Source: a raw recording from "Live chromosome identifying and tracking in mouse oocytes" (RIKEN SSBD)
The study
The authors follow individual chromosomes in live mouse oocytes during meiosis I, to ask how chromosome size and position on the spindle relate to segregation errors.

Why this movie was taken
It is one of nine control-IgG oocytes (strain B6D2F1/J) serving as controls for Trim-Away, antibody-directed degradation, of the cohesin subunit Rec8; the Rec8-depleted oocytes are not in this set. Mouse age, IgG dose and treatment time are unknown. Left panel: maximum projection of 17 confocal planes 1.5 µm apart; magenta is H2B-SNAP (chromosomes), green is tdTomato-CENP-C (kinetochores), overlap whitish; channel identities are inferred from appearance. Right panel: transmitted light, middle plane, same field. Each panel is 30.4 µm wide and shows only part of the oocyte. 210 frames, 3 min apart according to the archive, 0 to 627 min; time 0 is the start of recording, not a known meiotic event. Limits: the stack seems registered (shifting black edges) and the field appears to follow the chromosomes, so their travel through the cell is not shown directly. Depth is lost in the projection, the spindle is unlabelled and may lie at any angle, and contrast is fixed without bleach correction.

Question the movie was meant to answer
How do the chromosomes and their kinetochores change in arrangement, shape and position during the recording in a control oocyte, and when?

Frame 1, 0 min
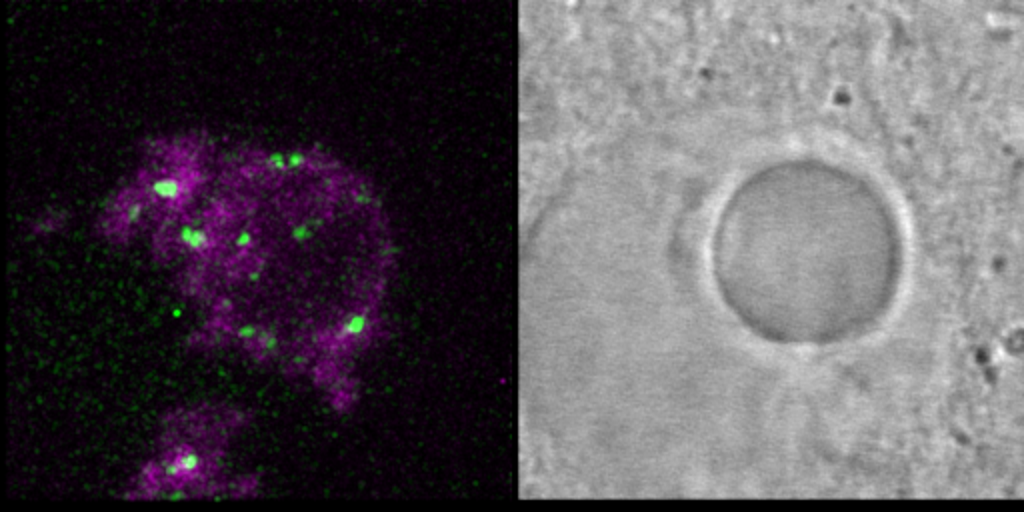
This is a fully grown mouse oocyte, arrested in prophase I with its nucleus, the germinal vesicle, apparently intact. It carries 20 bivalents, each a pair of homologues joined by crossovers and by Rec8-containing cohesin along their arms. In normal meiosis I, the nuclear envelope breaks down, the chromatin condenses, and a spindle without centrosomes captures the kinetochores and aligns the bivalents. Separase then cleaves arm cohesin, so homologues part while sister centromeres stay together. This control received non-specific IgG, so Rec8 should remain, and its chromosomes give the baseline against which losing cohesion can be judged.

At this moment the chromosomes are still decondensed. H2B forms a diffuse, uneven shell around a smooth sphere about 11 µm wide, the large compact nucleolus typical of such oocytes, with further chromatin patches extending away from it. CENP-C marks roughly a dozen spots of unequal brightness, many on or near the nucleolar surface and one group in a separate chromatin patch. That is fewer than the 40 homologue centromeres, probably because several cluster in shared heterochromatin, although projection and dim signals also hide some. Smooth nucleoplasm beside the nucleolus, bounded by granular cytoplasm, suggests that envelope breakdown has not yet happened.

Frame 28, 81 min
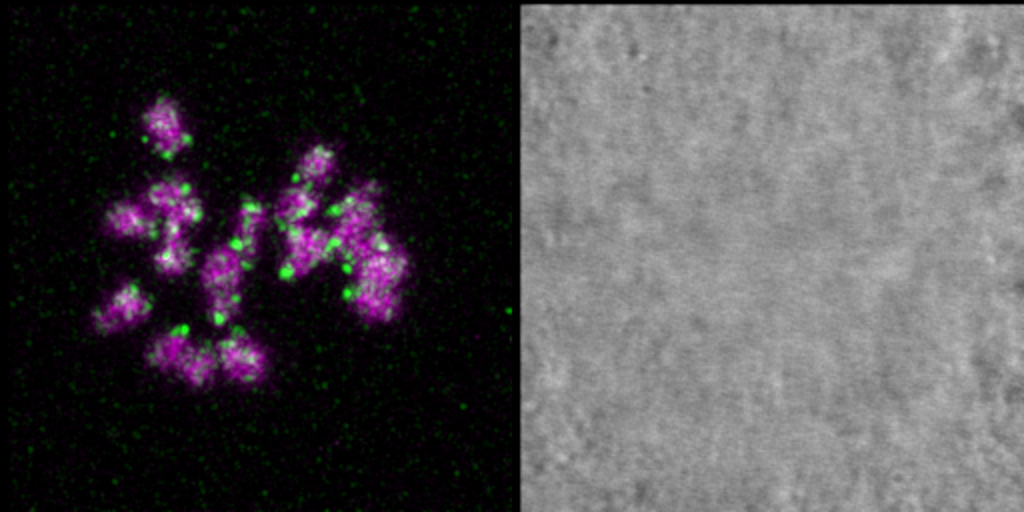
The oocyte has resumed meiosis: its nuclear envelope broke down between 21 and 27 min, and its chromatin is now resolved into separate, condensed chromosomes. The faint CENP-C haze of the nucleoplasm roughly halves by 24 min, when the nucleolus and nuclear boundary are still visible, and by 27 min all three have gone. That order fits a soluble pool escaping through an envelope that is already opening. Rising CDK1–cyclin B activity normally drives this disassembly.

CENP-C then spreads over the chromatin: its typical signal there triples between 27 and 36 min while H2B barely changes, then falls by about a third by 81 min. Bleed-through from H2B cannot explain this, so CENP-C probably binds non-centromeric chromatin for a time. Meanwhile its large clusters give way to smaller spots, many at chromosome edges, consistent with centromeres separating from shared heterochromatin.

Chromatin collapsed inward quickly, briefly keeping a ring-like remnant of the perinucleolar shell, then formed a dense tangle by 42 min. Between 54 and 81 min it untangled more gradually into compact bodies, presumably bivalents being shaped by condensin. Fewer than 20 are distinguishable, so some overlap. The bivalents remain scattered without a plate, suggesting early prometaphase.

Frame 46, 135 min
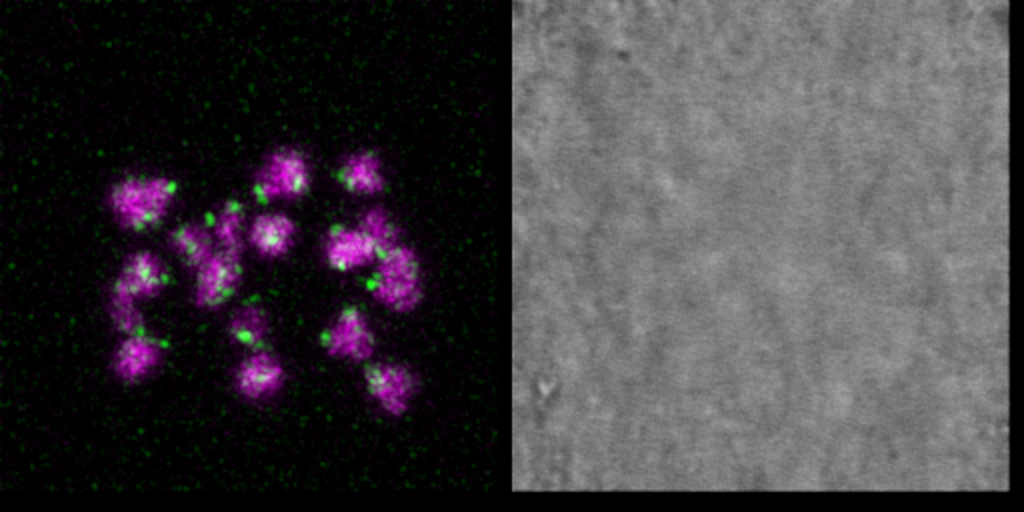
The oocyte is still in prometaphase, about two hours after envelope breakdown, and its bivalents are sorting into separate positions without forming a plate. The crowded groups of 81 min open gradually: the chain near the top resolves between 99 and 117 min, and one bivalent leaves the cluster opposite the elongated central one by 117 min. The whole set still spans about 19 µm, so this is mainly rearrangement, while individual bivalents look rounder and better separated.

CENP-C keeps fading from the chromosome arms, by about 40% since 81 min, while its brightest spots dim much less and H2B holds steady. The label is therefore becoming concentrated at kinetochores.

Among peripheral bivalents, about 60% of CENP-C spots lie on the side facing the group's interior and about 20% on the outer side. In other mouse oocytes, bivalents move over the surface of the early spindle to form a prometaphase belt (PMC12457643); something similar is probably happening here, with kinetochores facing in and arms pushed out.

From 99 to 117 min, one slender central bivalent has CENP-C at both ends, suggesting opposing pulls on its homologues. By 135 min it overlaps neighbours, so lasting bi-orientation cannot be judged.

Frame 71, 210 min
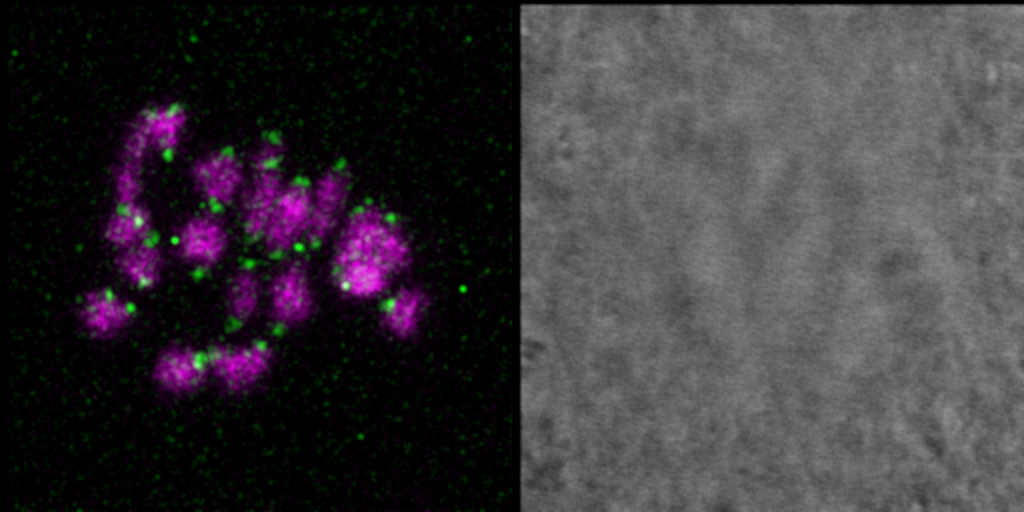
The bivalents are coming under opposing pulls, and many now point along a shared axis, so a bipolar spindle is probably acting on them, although they have not formed a plate. The change builds gradually: by 159 min two slender neighbours lie parallel with CENP-C near their tips, and by 186–198 min several more carry CENP-C at opposite ends, often just beyond the H2B signal. This suggests that homologous kinetochores are pulled toward opposite poles while crossovers and arm cohesion resist, stretching the bivalent. It strengthens the earlier hint of bi-orientation, though attachments are not shown directly.

Alignment lags behind this orientation. The bivalents form an open arc at 174 min, then upper and lower groups whose gap is partly filled by 210 min, yet the set still spans about 20 µm. Some remain off-axis or have CENP-C mainly on one visible side, perhaps because they are not yet bi-oriented or are tilted in depth. A thin chromatin strand on one flank at 210 min could be a highly stretched bivalent or overlapping neighbours.

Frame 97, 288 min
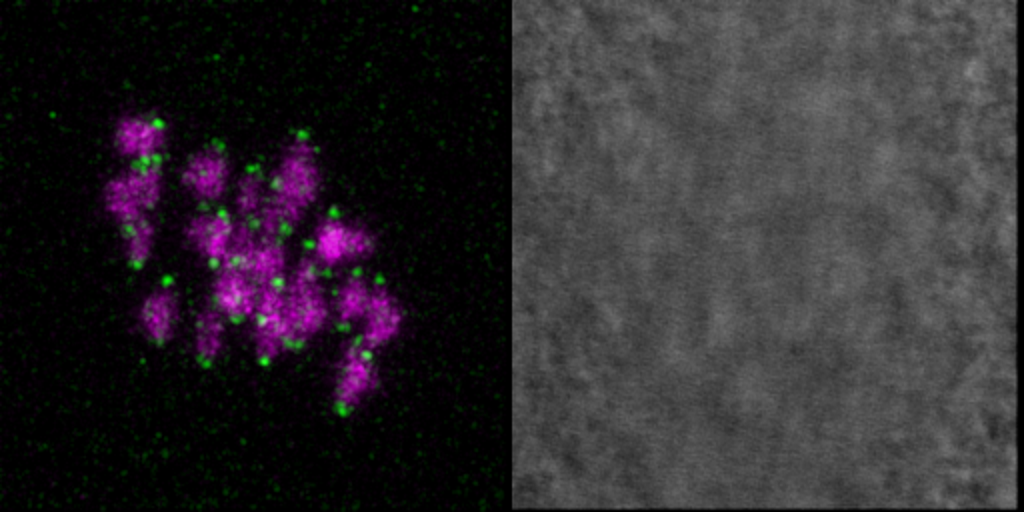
The bivalents are still in prometaphase: tension along a common axis is becoming more widespread, but they are not settling at a shared equator. At 222 min the thin strand from the last note stands apart as one slender body with CENP-C near both ends, which favours a single stretched bivalent over overlapping neighbours. By 249 min most visible bivalents lie roughly parallel with CENP-C at opposite tips, suggesting that more homologue pairs are bi-oriented and that crossovers and arm cohesion are holding against the pull.

Position remains unstable. A gap between two groups reopens at 261 min, then fills by 276–288 min as bivalents crowd the middle. Outliers persist on both flanks and the set still spans about 18 µm along the pulling axis, so this is partial congression. Fluctuating kinetochore pulling and pushing on chromosome arms probably drive these shifts. Smoother cytoplasm around the chromosomes, bordered by granules, fits a spindle excluding organelles.

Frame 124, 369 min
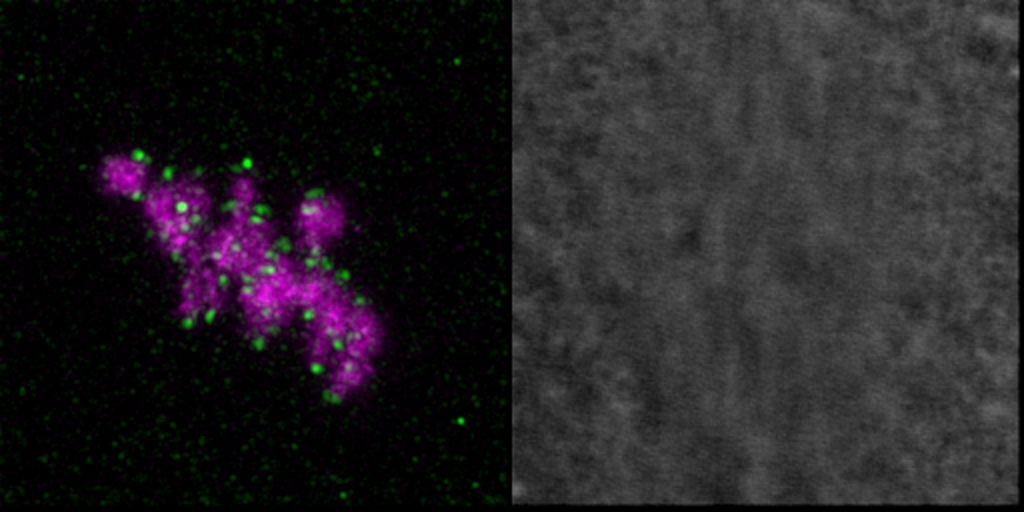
The oocyte's bivalents are now gathering, almost six hours after envelope breakdown, but into a crowded oblique band rather than a plate. First the set loosens. One bivalent parts from the group at about 297 min and stays outside it for some 50 min, farthest out near 324 min, although CENP-C marks its opposite ends. Apparent bi-orientation therefore does not by itself ensure equatorial position. A second small group stands off the opposite flank from about 294 min, so the set stretches along the pulling axis from about 17 µm at 288 min to 22 µm at 324 min.

The gathering comes mainly between 330 and 354 min, when that outlier and the opposite flanking group join the rest, and the spread falls to about 15 µm. Stronger kinetochore-fibre pulling, balanced by forces on the arms, is a probable cause; projection tilt or spindle rotation may exaggerate the narrowing.

The band is not perpendicular to the slender bivalents, and one bivalent stands off its flank at 369 min, so alignment is incomplete. CENP-C persists along both margins with no separating sets, consistent with intact arm cohesion. Faint transmitted-light streaks parallel to the bivalents may be spindle fibres.

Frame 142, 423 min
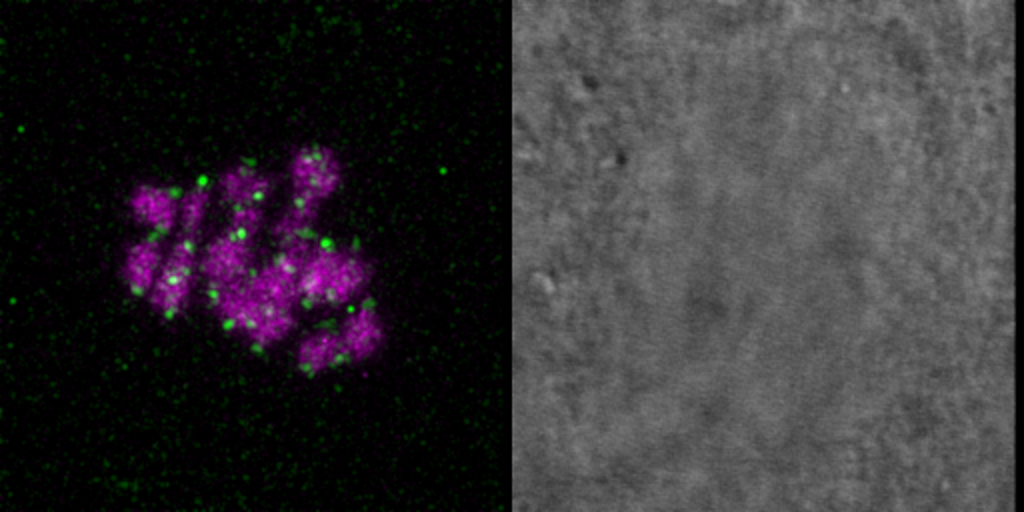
The oocyte remains in late prometaphase: its bivalents are still exchanging positions under tension, and the band of 369 min does not hold. It loosens from 372 min, when two bivalents stand off one flank, and by 387 min single bivalents stand off both, so the set's spread along the pulling axis rises from about 15 to 18 µm. Most of these outliers then draw inward by 405 min, narrowing the set to about 13 µm, but by 414–423 min gaps reopen within a span of about 14 µm.

The pull itself persists. Slender bodies lie parallel with CENP-C at opposite tips, and one strand reaches about 8 µm, although a CENP-C spot along it means two overlapping bivalents are possible. Even rounded outliers often carry CENP-C on opposite sides. Kinetochore pulling and forces on the arms are probably not yet balanced at one equator, while shifting spindle tilt could alter the apparent spacing. No homologue sets separate, consistent with intact arm cohesion and, presumably, inactive separase.

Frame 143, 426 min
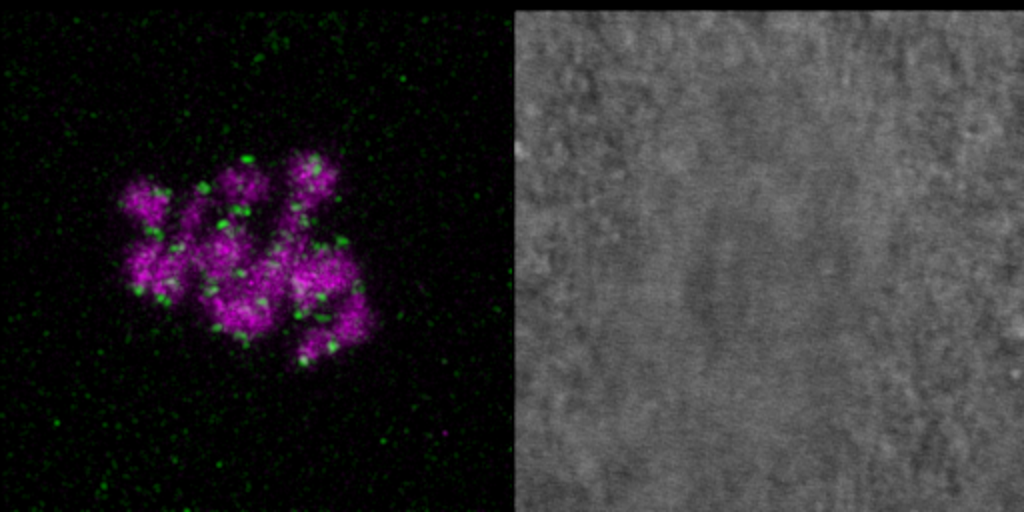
The oocyte has not visibly changed stage in these three minutes: its bivalents remain in crowded late prometaphase, under tension but without a clean plate. The set keeps nearly the same outline and still spans about 13 µm along the pulling axis, and most bivalents can be matched to their previous positions.

Only local spacing shifts. On one flank, a slender body and its shorter neighbour now overlap at their lower ends, while the upper-middle bivalent stands more clearly apart from the chromatin below it. That bivalent carries CENP-C on opposite sides, which fits a whole, bi-oriented bivalent better than a homologue already released. Small position or tilt changes under uneven kinetochore pulling probably explain both shifts.

Several CENP-C signals appear as close pairs, possibly sister kinetochores side by side, though overlapping bivalents could look the same. No two chromosome sets are moving apart, so nothing here indicates anaphase onset.

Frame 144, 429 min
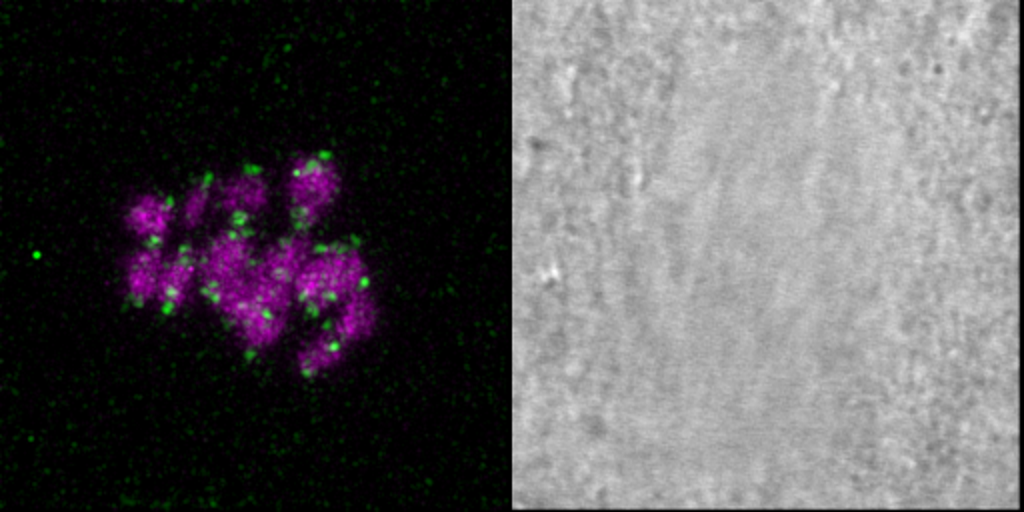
The oocyte probably remains in late prometaphase, but one slender bivalent is now a candidate for homologue separation. At 426 min a faint H2B strand ran from its upper tip into the chromatin below; at 429 min a gap cuts that strand, leaving a short upper body with clear CENP-C only at its outer end. This could be a single homologue whose cohesion or crossover link has given way. It could equally be a stretched bivalent whose link is now too thin to detect, or overlapping neighbours pulled apart by a small tilt, and one frame cannot decide.

The other upper bodies still carry CENP-C on opposite sides, so they look like whole bivalents under tension. The paired bodies on the lower flank have parted into two parallel bivalents with CENP-C at both ends, showing that overlap is resolving. The set still spans about 13 µm with no coordinated poleward movement, so general separase activation is not evident.

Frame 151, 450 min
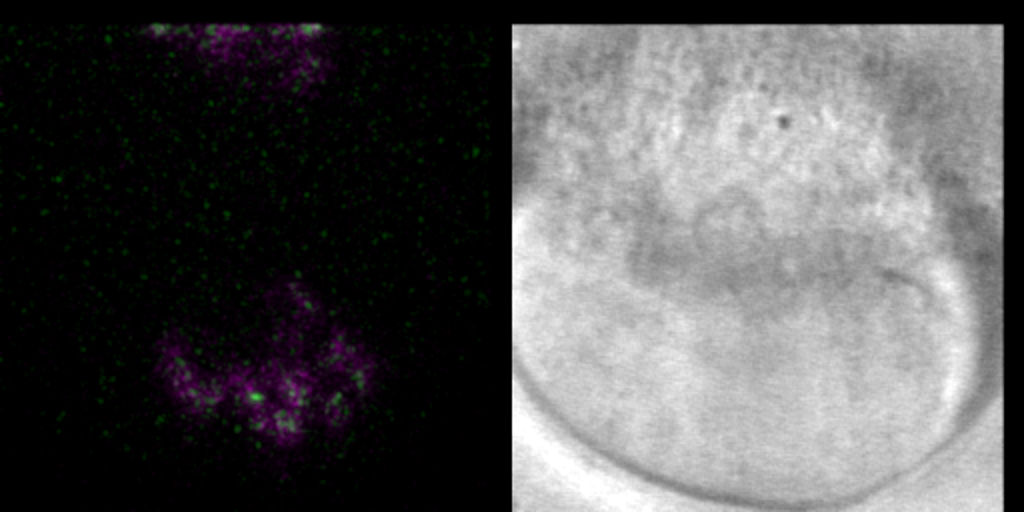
The oocyte enters anaphase I: homologues separate, and one set moves into what is probably the forming first polar body. At 432 min the slender body suspect at 429 min moves farther outward, CENP-C leading, so that gap was probably an early homologue separation rather than tilt. By 435 min two groups are parting, their centres are about 15 µm apart at 438 min, and at least 24 µm by 444–447 min. Separation is abrupt and largely synchronous, fitting separase cleavage of arm Rec8 and release of crossovers, even though no clean plate formed beforehand. Many chromosomes carry CENP-C on their poleward ends, and a few bodies trail the lower set at 438 min without being stranded.

By 441 min the lower set occupies a protruding lobe about 20 µm wide, and by 447 min the lobe is about 28 µm wide with a narrowed neck against granular cytoplasm. In other mouse oocytes, spindle movement after anaphase onset pushes out such a protrusion (PMC6168559), and a contracting actomyosin furrow would explain the neck; abscission is not shown. The other set lies beyond the neck in the granular cytoplasm, partly outside the field.

Relative to H2B, CENP-C on the chromosomes rises by about half by 441–447 min. The lower set then dims too fast for simple degradation or bleaching, probably because it shifts in depth.

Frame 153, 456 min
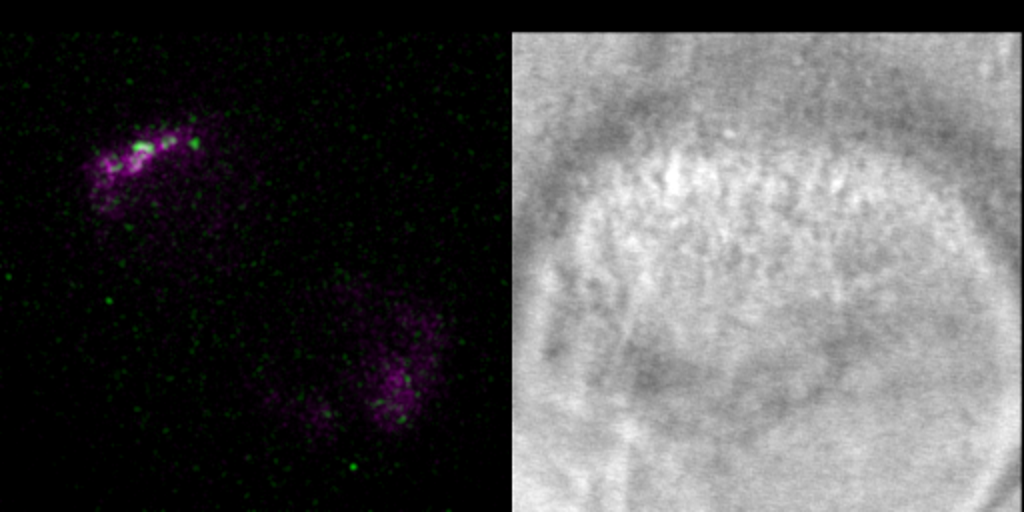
The oocyte is in late anaphase I, perhaps entering telophase, and one homologue set has gathered into a tight plate while remaining well apart from its partner. By 453 min the set that was leaving the field is back in view as a curved band about 7 µm long. It sharpens slightly by 456 min, with CENP-C concentrated mainly along the edge away from the other set. This fits kinetochores leading at a spindle pole, with chromosome arms trailing.

The projected centres are now about 19 µm apart, less than the 24 µm of 444–447 min, while the line joining them has swung by about 45° since 450 min. The whole cell is therefore probably rolling, rather than the spindle shortening. The opposite set blurs and dims while the compact set brightens, so a depth shift or tilt is likelier than decondensation.

The neck is no longer seen, but the rounded outline is still only about 30 µm across, far smaller than a whole mouse oocyte of about 80 µm. It is probably the same lobe, now overlapped by granular cytoplasm as the cell turns. The compact set lies on the granular side of it, so it is probably the set the oocyte keeps.

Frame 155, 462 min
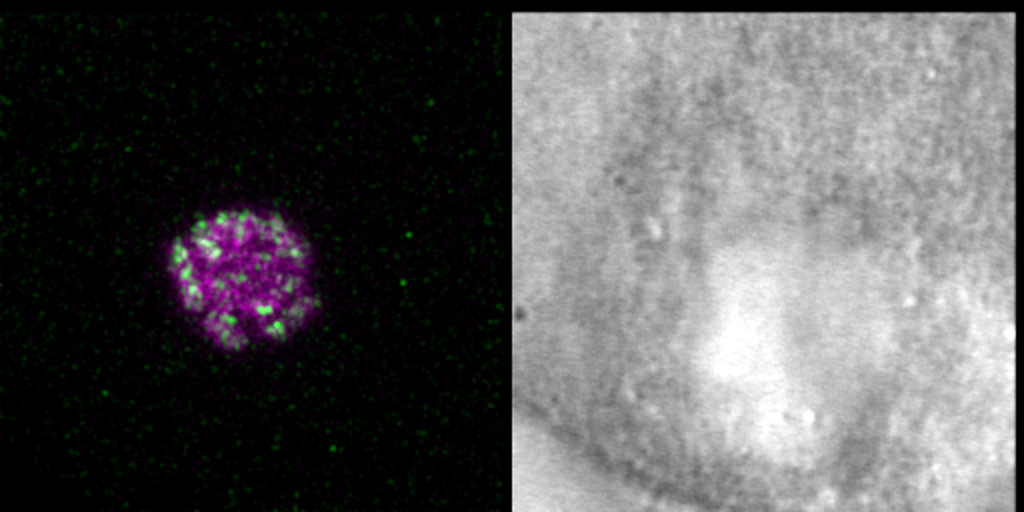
The homologue set seen edge-on at 456 min is a compact disc, now turned to show its broad face. Its curved band opens into an oblique ring at 459 min and a filled, nearly round plate about 9 µm wide by 462 min. A change in viewing angle explains this better than chromosomes spreading, because the band was already about 7 µm long. CENP-C, previously concentrated along the poleward edge, is now distributed across the disc and around its rim. Many signals form close pairs, consistent with sister centromeres remaining joined by protected cohesin, though overlap prevents a reliable count.

CENP-C relative to H2B is now nearly double its value before anaphase, with more label between the spots. Crowding of kinetochores in the small disc, renewed binding along the chromatin, or both could cause this.

The partner set fades at 459 min and is absent at 462 min, probably outside the imaged depth or field. The cell outline changes simultaneously, supporting a roll of the whole oocyte. The disc now lies within broad granular cytoplasm, as expected of a retained set. H2B remains compact; abscission is still unresolved.

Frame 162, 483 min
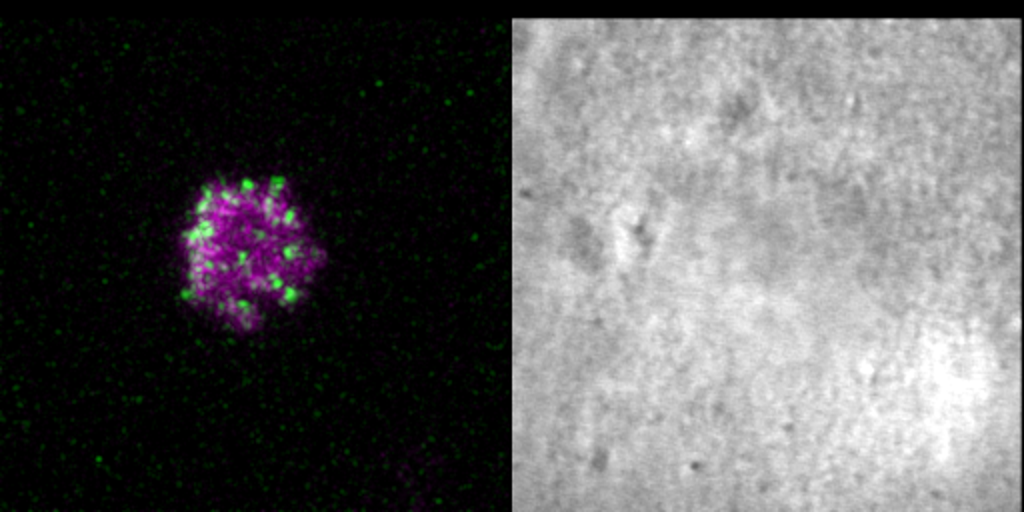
The oocyte keeps this homologue set packed together after anaphase I, with no sign yet that the chromosomes are dispersing onto a second spindle. The disc stays about 9 µm across and only its outline becomes more angular, so the turn to a face-on view is essentially complete. H2B remains compact, as expected because mouse oocytes normally enter meiosis II without rebuilding an interphase nucleus.

CENP-C holds steady as well. Roughly 40–50 signals remain resolvable around the rim and across the face, and their brightness, size and ratio to H2B show no lasting change. The high CENP-C level reached after anaphase is therefore a maintained state of the compact set. Individual spots brighten and fade between frames as they overlap or change depth, so sister-kinetochore spacing cannot be judged.

The cell margin recedes beyond the field by 477 min, and faint H2B, probably the partner set, reappears about 18 µm away at 483 min. Continued rolling of the oocyte could explain both. Abscission remains unresolved.

